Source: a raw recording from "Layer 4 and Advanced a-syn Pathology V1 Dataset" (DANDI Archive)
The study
Alpha-synuclein preformed fibrils, which seed Lewy-like aggregates, were injected into mouse primary visual cortex (V1), and neuronal calcium was imaged there in vivo. One set covers layer 4 (Scnn1a-Cre:GCaMP8s mice, 3-6 months after injection), the other a later stage (Thy1-jRGECO1a mice, 11-13 months).

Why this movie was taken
It is one of many runs collected to follow neuronal activity; it was not chosen for what it shows and may be uneventful. Live Thy1-jRGECO1a mouse 1226, V1, 11 months after injection, spontaneous run. The file does not say whether this mouse got fibrils or was a control. Two-photon imaging of jRGECO1a, a red calcium indicator in excitatory neurons that brightens when they fire; it does not label aggregates. Left: fluorescence, fixed contrast. Right: same field, dF/F against each pixel's 30th percentile in this clip, 0% (black) to +43% (white); fine speckle is noise, embossed edges are tissue motion. Excerpt: raw frames 1831-2430 of 3000 at 10 Hz, 4 averaged per frame (0.4 s), 150 frames, 0-59.6 s of clip time. Frames were rigidly aligned (largest shift 2 px) and smoothed in time and space, so brief or faint events are blurred. Bleaching is uncorrected. Scale not recorded; the view may be rotated or mirrored.

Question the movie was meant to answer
During a run without a stated stimulus, does fluorescence change in this field, where and when, and are any changes isolated or shared across the field?

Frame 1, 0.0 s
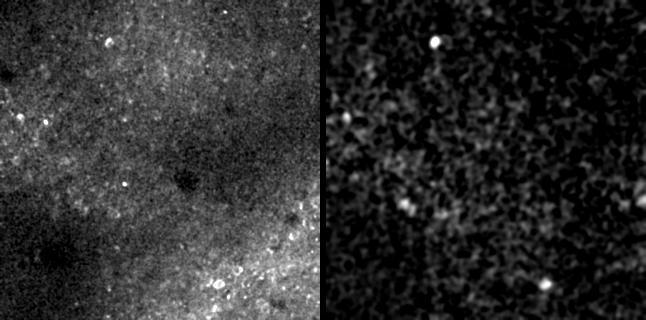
This field holds excitatory neurons of mouse visual cortex, with their cell bodies sitting in a mesh of dendrites and axons (neuropil). When a neuron fires, voltage-gated channels admit calcium, which binds the calmodulin part of jRGECO1a and brightens it. The signal fades quickly once firing stops, with half-decay times of about 0.11-0.18 s in Thy1-jRGECO1a visual cortex (PMC6181368), so a signal held for a second or more implies continued spiking. Without a stated stimulus, V1 is normally still active, driven by recurrent input and by arousal and movement. Elsewhere, seeded alpha-synuclein raised spontaneous firing in mouse somatosensory cortex, and synchrony during whisking (PMC8643497), but this mouse's treatment is unknown and jRGECO1a cannot show aggregates. The run asks whether neurons here brighten alone or together.

At the start, activity is sparse. Several ring-shaped somata, their nuclei probably excluding the indicator, cluster in the brightest tissue, and one of them is well above its own baseline. An isolated soma-like profile far across the field is also elevated, as are a small paired spot in the dimmer neuropil and a few sites at the field's margins. Most of the remaining tissue is near baseline, so calcium is raised locally rather than field-wide. Large dark areas are probably vessels or their shadows. Compact steady puncta may be jRGECO1a in lysosomes, where it accumulates in these mice (PMC6181368), or age pigment, so brightness alone does not mean firing.

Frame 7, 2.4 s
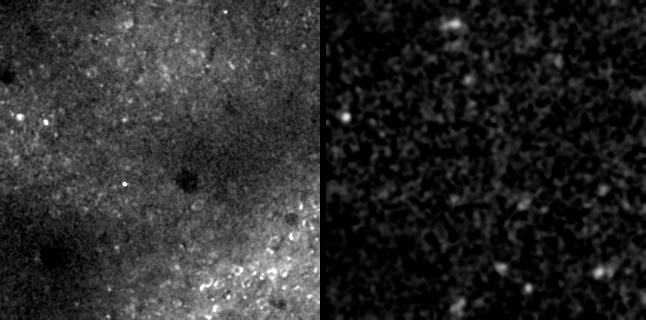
The neurons active at the start fall quiet and a mostly different set takes over, so activity turns over cell by cell. The isolated soma dims over roughly a second, as do the paired neuropil spot and the far-margin site, consistent with firing stopping and calcium being cleared from jRGECO1a. The elevated soma in the bright cluster drops sooner, so its burst had probably ended earlier.

After a lull near 1.2 s, one cell in the soma-rich tissue brightens by 1.6 s and is fading again as several neighbours rise by 2.0-2.4 s. An elongated or paired site near the opposite edge joins them. This clustering in time suggests loosely shared drive, perhaps recurrent input or arousal, but onsets are staggered and most tissue stays near baseline.

A compact spot near one margin fades and then brightens again while a steady punctum beside it does not, favouring repeated calcium entry over focus drift, and over pigment as its source.

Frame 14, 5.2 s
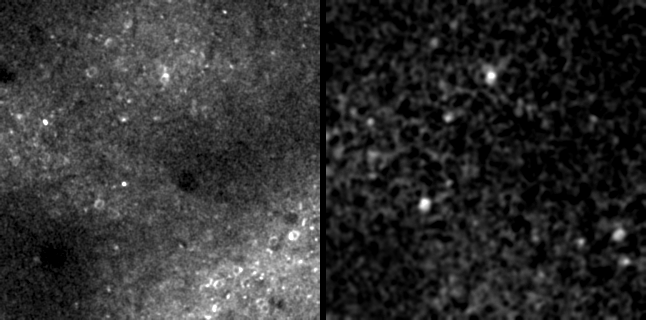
A second staggered round of firing replaces the first after a brief lull. Most active neurons in the soma-rich tissue fade by 3.2 s, though one compact source there strengthens and lingers past 4.0 s. The blinking margin spot stays high until 4.0 s and drops by 4.4 s, suggesting sustained or repeated firing, then clearance. Two sites beside it are raised at 3.2 s and gone by 4.0 s.

From 4.8 s, two widely separated cells in the dimmer tissue brighten, one with a clear ring-shaped soma, and by 5.2 s a ring-shaped neuron in the dense cluster joins them. Near-coincident onsets across such distances hint at shared drive, possibly arousal or movement, but few cells take part.

A faint, patchy rise, about 2% on average, appears beside the dense somata and in the dimmer tissue near the opposite margin. It could be neuropil input. However, the fine structure of the tissue departs slightly from its usual pattern at the same time, so a small focus shift may contribute; the strongest local rises are harder to explain that way.

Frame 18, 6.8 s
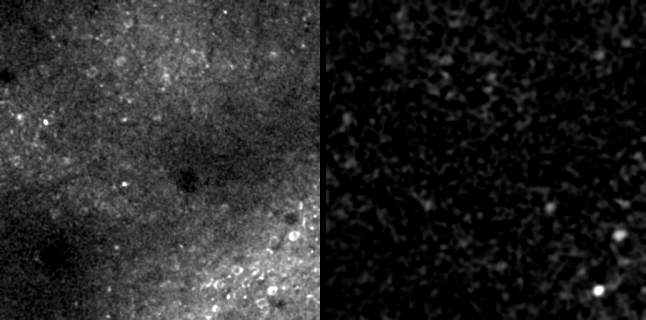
Activity shifts from the dimmer tissue into the dense soma cluster, again as a staggered relay rather than a shared event. The two widely separated neurons that rose together stay high until about 5.6 s, then fade to a third or less of their peak by 6.8 s. This fall takes over a second, longer than jRGECO1a alone needs, so their firing probably tapered off in parallel, which modestly supports shared input.

The ring-shaped neuron in the cluster keeps accumulating calcium, peaks around 6.0-6.4 s so that its dark centre fills in, and is partly down by 6.8 s. This slow climb suggests a spike train rather than a single spike. A compact neighbour lingers until 6.4 s, then drops. Another soma in the cluster starts rising at 6.0 s and is the strongest in the field at 6.8 s, while a weaker site outside the cluster appears over the same period.

The faint broad rise also subsides by 6.8 s as the vessel-like profile sharpens, so focus change remains as plausible as neuropil input for that component.

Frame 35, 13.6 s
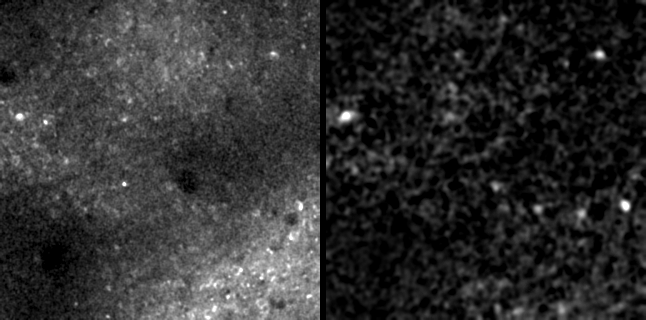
Firing stays sparse and passes between neurons, with a lull near 10.4 s between two rounds. The two cluster neurons active at 6.8 s are near baseline by 8.0 s, when other cells in the cluster and sites near one margin are strongly raised, with a brief diffuse rise over that side of the field; most of these fade through 9.2 s. A soma beside the dark shadow then brightens, peaking at 11.2 s, with a weaker neuron elsewhere in the dim tissue, and both are down by 12.4 s, as expected if brief firing ended and calcium was cleared.

An isolated neuron across the field, already strongly active at 8.0-8.4 s, fires again from 11.6 s, holds near its peak to 13.2 s and is lower but still elevated at 13.6 s. Over a second at that level implies sustained spiking. Different cells thus seem to fire in separate bouts, probably on differing mixes of local input.

The blinking margin spot climbs from 12.4 s and is strong by 12.8 s, while the tissue still looks as usual, which favours calcium entry. Ring outlines in the cluster fade only at 13.2-13.6 s, suggesting that the imaged depth then begins to shift, so the new rises in and beside the cluster at that time are weak evidence of shared firing.

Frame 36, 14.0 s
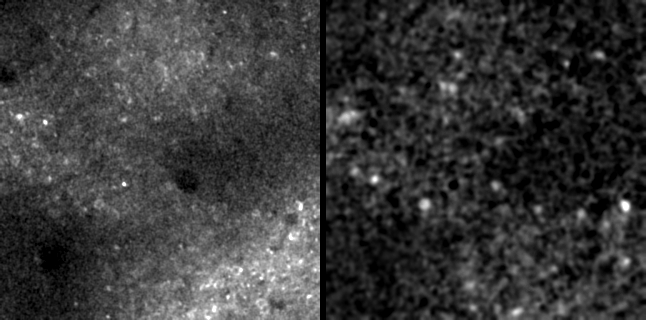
Two neurons in the dimmer tissue become active as the isolated neuron across the field falls back, so firing again passes between cells, now on top of a rise shared by the whole field. One newly raised source fills a soma-sized disc and matches a ring-shaped cell in the fluorescence; the other is more compact and could be a small soma or process. Both were near baseline 0.4 s earlier, consistent with rapid calcium entry during a short burst, while the isolated neuron's decline fits slowing spikes and clearance. A site at the edge of the dense cluster stays high.

Mean fluorescence is now about 5% above its usual level, and every part of the field contributes. Neuropil input shared across the tissue could do this; in V1, neuropil calcium is far more coherent over distance than the firing of single cells (PMC5519560). Yet the dark vessel-like profile is losing contrast and small steady puncta are weaker, so the imaged plane is still moving in depth. That displacement may add to the broad rise and to some of the new somatic signals.

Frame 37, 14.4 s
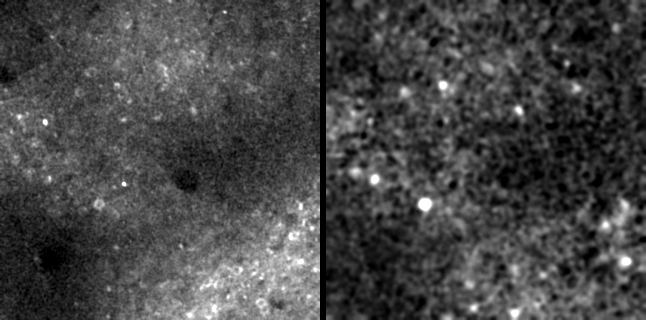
The whole field brightens together, the broadest event so far, and many more compact sources join in. Mean fluorescence reaches about 9% above its usual level, with every part of the tissue raised, and about 40 of 300 monitored sites stand out above that background, against a usual seven or so. The two sources newly active at 14.0 s keep gaining calcium. The ring-shaped soma now fills a bright disc in dF/F while its rim brightens in the fluorescence, suggesting continued spiking rather than one spike. Its compact partner strengthens too, and several other sites in the dimmer tissue brighten within the same 0.4 s.

Participation is not uniform: the isolated neuron has faded to near the raised background, the cluster-edge site that had stayed high drops slightly, and another neuron in the cluster rises. These opposite changes argue against a single brightness artefact.

A surge of neuropil and somatic firing driven by arousal or movement is plausible, but neither was measured. The vessel-like profile blurs and small puncta weaken at the same time, so the tissue is also displaced in depth, as would be expected if the mouse moved, and some sources may simply have entered the imaged plane.

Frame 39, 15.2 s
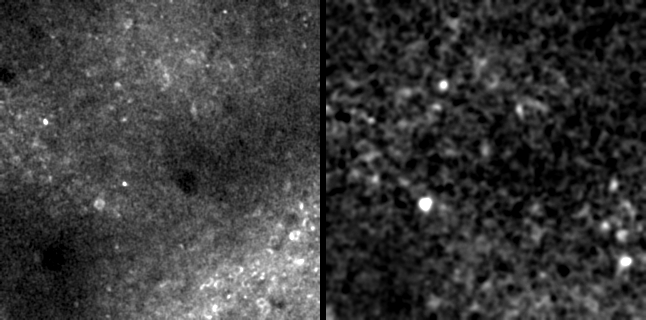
The field-wide signal holds to 14.8 s and then starts to fall, leaving a few strongly active neurons standing clear of it. Mean fluorescence is about 9% above its usual level at 14.8 s and still about 5% above at 15.2 s, so the shared rise is ebbing rather than over. Several compact sources in the dimmer tissue drop with it. Less neuropil firing and calcium clearance could explain this, but small puncta vanish from the fluorescence as a different ring-shaped soma comes into view near the dark vessel-like profile, so the imaged plane is also moving in depth.

The strongest ring-shaped neuron stands apart from this movement. It stays near its peak and its dark centre fills in further while its surroundings dim, favouring continued spiking with calcium accumulating in the soma. One compact source in the dim tissue and one soma in the dense cluster also stay high, and a neighbour in the cluster has been raised since 14.4 s. Individual firing therefore continues through the fall, while how much of the shared signal was neuronal remains open.

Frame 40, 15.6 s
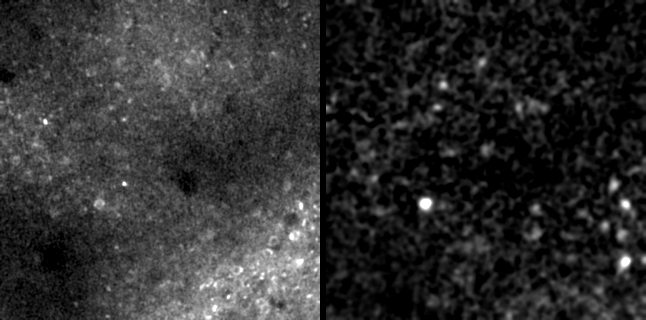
The field-wide signal keeps sinking while a few neurons hold their calcium, so activity is again confined to individual cells. Mean fluorescence is now within about 2% of its usual level. The strongest ring-shaped neuron stays near its peak in dF/F, and so does one soma in the dense cluster. Both have been high for over a second, much longer than jRGECO1a takes to fade, so they probably kept spiking.

The compact source in the dimmer tissue drops clearly within this 0.4 s, as expected if its burst ended, whereas a weaker source just beside it changes little. The cluster-edge source that was strong at 13.2-14.0 s, and lower during the shared rise, climbs back to full strength, and a site at the field's edge appears with it. These rises run against the general decline, which favours local calcium entry.

The broad fall could be neuropil input waning, but the soma that came into view near the vessel-like profile is losing its clear ring, so the imaged plane is probably still shifting. The cluster-edge source's dip and recovery may owe something to that, and the new edge site is the least secure.

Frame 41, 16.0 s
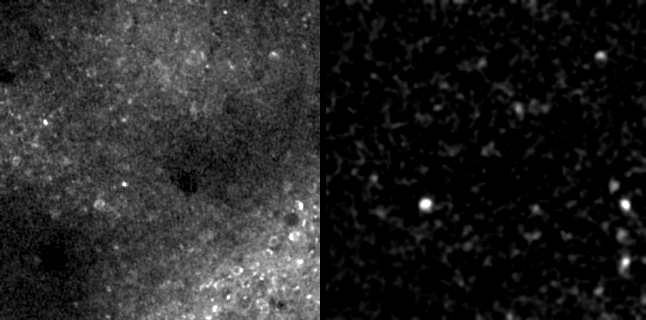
Activity narrows further to individual cells as the field sinks just below its usual level, and the isolated neuron across the field fires again. That cell, strong at 12.0-13.2 s, goes from near baseline to clearly raised within 0.4 s, and its faint soma brightens in the fluorescence too. Against a falling background this favours a new burst of spikes, although outlines near the cluster sharpen and refocusing could add to it.

The strongest ring-shaped neuron is still near its peak, about 1.6 s after first reaching it, so continued spiking fits far better than slow clearance. Beside the cluster, two strong sources part ways: one holds, while the other shrinks to a smaller core with a weaker extension, perhaps a process or an adjoining cell. The field-edge site that appeared at 15.6 s is already fading, as are several weak sites, which suits either brief calcium entry or a change of plane. Neighbouring cells thus follow separate time courses as the shared rise ends.

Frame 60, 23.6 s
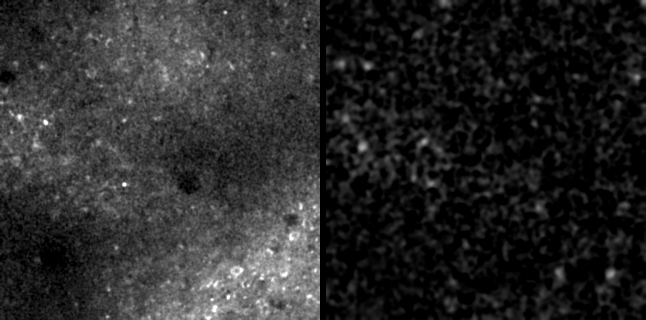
The shared rise is followed by a field-wide trough, after which sparse firing resumes in mostly different neurons. Mean fluorescence falls to about 8% below its usual level at 16.8 s, with every region lowered, and is nearly back by 19 s. By 17.2 s the strongest ring-shaped neuron has lost nearly all its signal and the two strong sources beside the cluster are gone, as expected if spiking stopped and calcium was cleared. The isolated neuron across the field still peaks at 16.4 s, so single cells can fire as the field sinks. Cluster rings stay fairly sharp, making blur a weak explanation for the trough. Fine structure loses somewhat less contrast than the field loses light, so less neuropil calcium, absorption by dilating vessels and a small depth shift could each contribute.

At 20.0 s almost no cell stands out. At 21.2 s one compact neuron in the dimmer tissue brightens strongly and is near baseline by 22.4 s, suggesting a brief burst. A cluster neuron peaks strongly at 21.6 s and is nearly quiet at 22.4 s, when a ring-shaped cluster soma and separate dim-tissue sites are raised. At 23.6 s that soma is weaker while its earlier-firing neighbour rises again, so cells still follow separate time courses.

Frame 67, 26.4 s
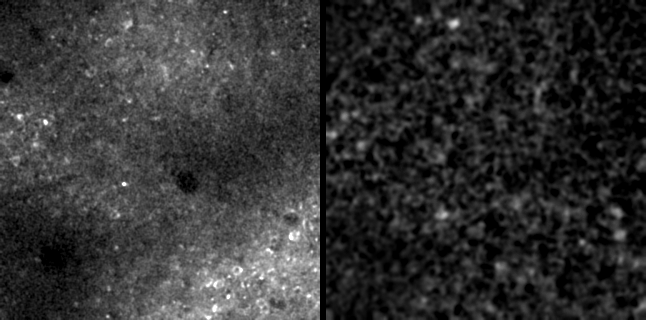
Two compact neurons in the dimmer tissue fire almost together, a clear paired event. Both are faintly raised at 23.6 s, jump to strong signal by 24.0 s and stay high through 24.8 s, while nearby steady puncta barely change. This favours calcium entry during bursts over a focus shift. A faint haze between them at 24.0-24.4 s could be active neuropil, and their joint onset suggests common input, although a direct connection cannot be shown.

They recover differently: one is near baseline by 25.6 s, while the other drops by half at 25.2 s, partly recovers at 26.0 s and is still raised at 26.4 s, most simply because it fired again. Several cells in and around the dense cluster rise at 24.4-24.8 s and mostly fade by 25.6 s, so recruitment is loose and delayed.

By 26.4 s a site near one margin has brightened, with a faint rise of about 3% spread over the field. Vessel-like profiles near the cluster change contrast too, so a depth shift may contribute to both.

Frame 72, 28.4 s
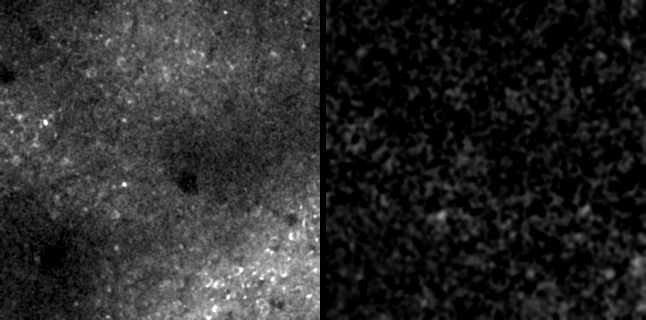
Three widely separated neurons fire in near synchrony, a broader coincidence than the earlier pair. One lies across the field from the dense cluster, one at the cluster's outer edge, and one beyond the dim tissue bordering it. All rise by 26.8 s, are strong at 27.2-27.6 s and fade by 28.4 s, as expected for short bursts followed by calcium clearance. Steady puncta hold their brightness, making a focus artefact unlikely. Common input, perhaps from arousal, is plausible, but three cells could also coincide by chance.

They fire as a faint rise, about 3% and present over most of the tissue at 26.4-26.8 s, subsides; this may be neuropil input. A fourth source near the opposite margin joins at 27.2 s and is nearly gone by 28.0 s. The margin site raised at 26.4 s is already falling at 26.8 s, so it is not part of the group.

By 28.4 s most tissue is back at or just below its usual level. Cluster rings and the vessel-like shadow also change shape, so tissue movement may contribute alongside reduced neuropil activity.

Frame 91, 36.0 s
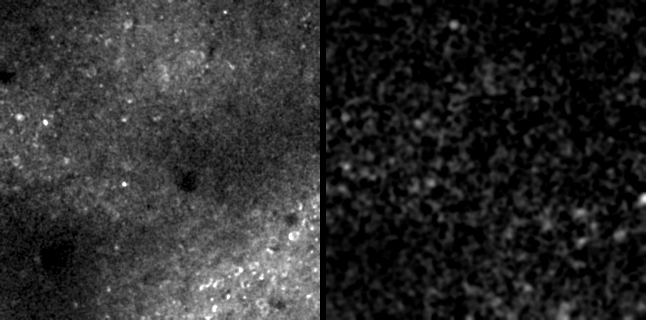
Firing stays sparse and keeps changing hands. A neuron in the dimmer tissue away from the cluster and a source at the cluster's edge are both raised at 29.6 s and strengthen by 30.8 s. The cluster-edge source is down by 32.0 s but modestly raised again at 33.6 s, which suggests repeated bursts rather than one slow decay. By 32.0 s other sites in the dimmer tissue and around the cluster have taken over, with a broad rise near the cluster that may be neuropil input.

At 34.8 s the background is at its lowest for this stretch, about 3% below its usual level, yet a cluster-border soma and the blinking margin spot stand out strongly while the spot's steady neighbour barely changes. Calcium entry confined to those two cells fits best, and their coincidence alone does not show common drive.

By 36.0 s the soma is near baseline and the spot has lost over half its signal, when an edge source and a ring-shaped cluster soma are raised. Outlines in the dimmer tissue have been replaced by a curved profile, so a depth shift may contribute to these rises and to the partial background recovery.

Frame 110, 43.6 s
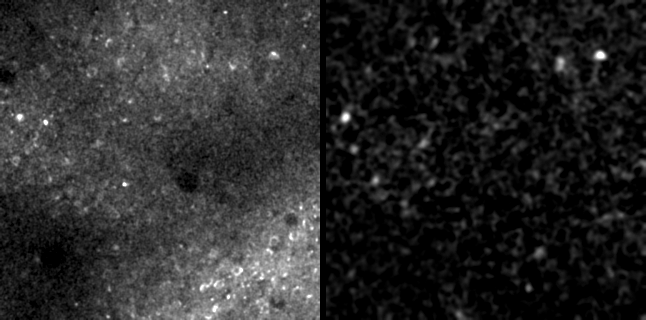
Firing continues as a sparse relay between individual neurons, broken by one burst shared across the dense cluster and distant tissue. A weak, diffuse signal at 37.2 s, possibly neuropil input, leaves few cells standing out. By 40.0 s a lone neuron in the dim tissue has brightened, and it is fading as several separated cells jump together by 40.4-40.8 s: two strong cluster cells, a cluster-border soma, a weaker distant cell and, in the dimmer tissue, one of the two neurons that fired as a pair at 24 s. Its former partner stays silent. Common input is plausible, but a coincidence of a few cells could still be chance. Most are well down by 42.4 s, which fits short bursts followed by calcium clearance.

A neuron across the field from the cluster is then strong at 42.4 s and partly down at 43.6 s, when the isolated neuron nearby, active several times before, is brighter still. Both somata also brighten in the fluorescence. This order could reflect shared local input, but it does not show that one drives the other.

The blinking margin spot is raised at 42.4 s and strong at 43.6 s beside its unchanged steady neighbour, again favouring calcium entry. The curved profile has gone, so the imaged depth probably still shifts.

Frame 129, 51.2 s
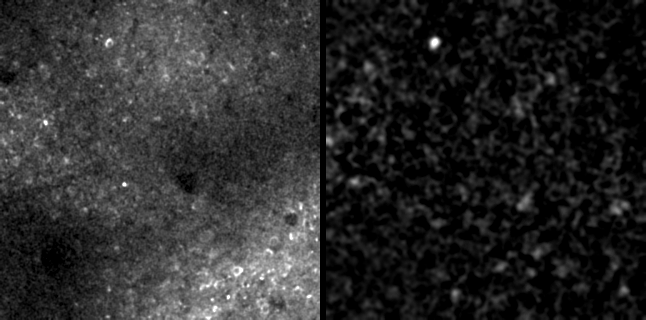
The neurons go through one loose round of firing in and around the dense cluster, then a long lull, before a single cell bursts strongly. Of the two somata across the field, one is near baseline by 44.8 s and the other at about half its peak, while a source at the cluster's outer margin is strongly raised. By 46.0 s that source has faded and several cluster and edge sites are up together, along with a few in the dimmer tissue; most are weak by 47.2 s. Shared drive could produce this grouping, but it is loose.

The blinking margin spot drops, recovers at 45.6-46.0 s and is gone by 47.2 s beside its steady neighbour, again suggesting repeated calcium entry.

The background is lowest at 48.8-49.2 s. As it bottoms out, the ring-shaped neuron that dominated at 14-16 s brightens moderately and is fading by 50.0 s, when a faint diffuse rise near the cluster may be neuropil input. At 51.2 s another ring-shaped neuron in the dimmer tissue stands out alone; it is the isolated soma that was active at the start, and it has fired several times since. Its rim brightens while most other tissue changes little, favouring a burst in that cell over refocusing.

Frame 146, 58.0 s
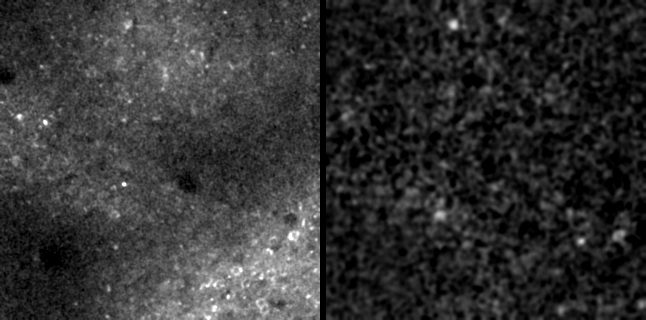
The neurons go through another loose round of firing, fall nearly silent, then show a weak shared rise. The lone ring-shaped neuron is near baseline by 52.4 s, consistent with a finished burst and calcium clearance, as scattered sites rise near both margins and around the cluster. Most fade quickly, but a cluster-edge source strengthens to 53.6 s and then drops, while a cluster source stays up through 54.4 s. These different durations suggest separate spike trains even if shared drive started the round.

The field is quietest around 54.4-55.6 s. At 56.8 s one compact neuron in the dimmer tissue brightens, and a site across the field that fired at 52.4-53.6 s is raised again.

By 58.0 s other dim-tissue and cluster-margin cells are raised with a diffuse rise, possibly neuropil input. A margin soma has become a clear ring as neighbouring outlines change, so a depth shift may contribute; steady puncta persist, but that does not exclude it.

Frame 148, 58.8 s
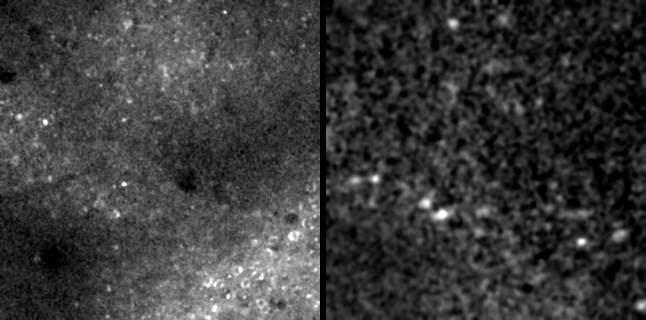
Firing spreads within a small patch of the dimmer tissue, as a second field-wide rise builds around it. Mean fluorescence is about 5% above its usual level at 58.4-58.8 s and over nine-tenths of the tissue takes part, smaller than the rise at 14.4 s but similarly widespread. A neuron raised at 58.0 s jumps to strong signal by 58.4 s and holds it, brightening in the fluorescence too, which fits a burst of several spikes. By 58.8 s an adjacent source is also strong: it is the ring-shaped neuron that dominated at 14-16 s. A pair of compact sites farther along the same tissue, weakly to modestly raised at 58.4 s, has strengthened. This order suggests shared local input or recurrent excitation, but cannot show that one cell drives the next.

At the cluster margin, the ring-shaped soma peaks at 58.4 s and then dims, while a compact source nearby stays high, so these cells keep separate time courses. New dark profiles appear and some faint puncta vanish by 58.8 s, so a depth shift may add to the broad rise and the latest arrivals; the first neuron's earlier rise is more secure.

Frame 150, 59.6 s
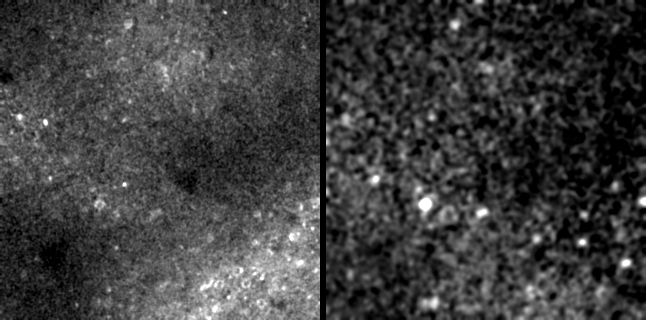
Activity passes along the small patch of dimmer tissue while the cell that started this round fades. That first neuron is past its peak by 59.2 s and only a ring of moderate signal remains at 59.6 s, probably because its firing slowed and calcium is being cleared. Its adjacent partner climbs through both steps, and a clear ring-shaped soma now brightens there in the fluorescence, suggesting continued spiking. Another neuron on the opposite side of the first jumps by 59.2 s and holds, while only one of the pair farther along stays high. These opposite changes modestly support local relayed drive.

At the cluster margin the ring-shaped soma is down to about half its peak by 59.2 s beside its still-raised compact neighbour, and two edge sources strengthen to 59.6 s. One of these lies next to the cluster and was also high at 5-6 s and 14-16 s, like the ring-shaped partner. Dark vessel-like profiles blur or vanish meanwhile, so a depth shift may contribute to both gains and losses, and the last frame is noisier, making its faint new sites insecure.

The clip ends not in a lull but within a field-wide rise, about 6-7% above the usual level and the highest since 14-15 s. Neuropil activity and tissue displacement remain possible sources.

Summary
Excitatory neurons in V1 fire without a stated stimulus, probably driven by recurrent input and arousal. Each burst admits calcium and jRGECO1a brightens; in Thy1-jRGECO1a mice it half-decays in about 0.11-0.18 s (PMC6181368), so signals held for seconds imply continued spiking. For most of the clip, small, changing sets of cells were active in the dense soma cluster, the dimmer tissue and the margins, separated by lulls. One episode was different. From 13.6 s the whole field brightened, to about 9% above its usual level at 14.4-14.8 s, then sank to about 8% below it at 16.8 s and was nearly back by 19 s. At the peak about 50 of 300 monitored sites stood out above the background, against a usual seven. One ring-shaped neuron outlasted the rise, still near its peak at 16.0 s and nearly down by 17.2 s. A second field-wide rise, to 6-7%, began near 58 s and was unfinished at the end. Between them, two neurons fired together at 24.0-24.8 s, three at 26.8-27.6 s and about five at 40.4-40.8 s. The indicator cannot show aggregates and treatment is unknown, so none of this can be attributed to alpha-synuclein.

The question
Largely answered for where and when; the cause of the shared changes is not. Fluorescence changes both locally and together. Isolated activity is clearest at 16.0-16.4 s, when a few neurons stand out against a sinking background, and at 43.6 s and 51.2 s. Small coincidences at 24, 27 and 40 s are within what chance allows, although activity outside the two large episodes clusters in time slightly more than chance. The rise and trough at 14-19 s and the final rise are shared across the whole field. The tissue's fine structure departed from its usual pattern during both rises, so depth displacement contributes; animal movement, which could bring displacement and neuropil activity together, is a likely but unrecorded link. In another mouse of this dataset broad rises also came with such structural change, while a grating run shows field-wide swings with little of it. I therefore see field-wide events, but cannot say how much of them is neuronal.

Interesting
First, the same ring-shaped neuron is strong at 4.8-6.0, 14.0-16.4 and 58.8-59.6 s, and a source beside the cluster is raised in all three episodes. They may belong to a recurring ensemble. All three are also times of structural change, so both might enter focus together; yet the neuron is still bright at 16.0 s, after the structure has largely returned. I am fairly sure it fires repeatedly, less sure of the grouping. Test: extract traces from the full run with depth correction and compare co-activity with time-shuffled data.

Second, the margin spot fades almost completely at 16.0 s and is strong at 12.8, 34.8 and 43.6 s, while its neighbour stays bright. It could be a small soma or process with low resting calcium. Repeated calcium entry is likely, since the 12.8 s rise preceded the depth shift. Test: volumetric imaging and a calcium-insensitive fluorophore.

Third, the trough after the first rise is unexplained. It lowered every region, whereas fine structure lost somewhat less contrast, so reduced neuropil calcium is possible, with vessel dilation or depth shift contributing. Confidence is low. Test: record pupil, locomotion and vessel diameter alongside a calcium-insensitive reference channel.

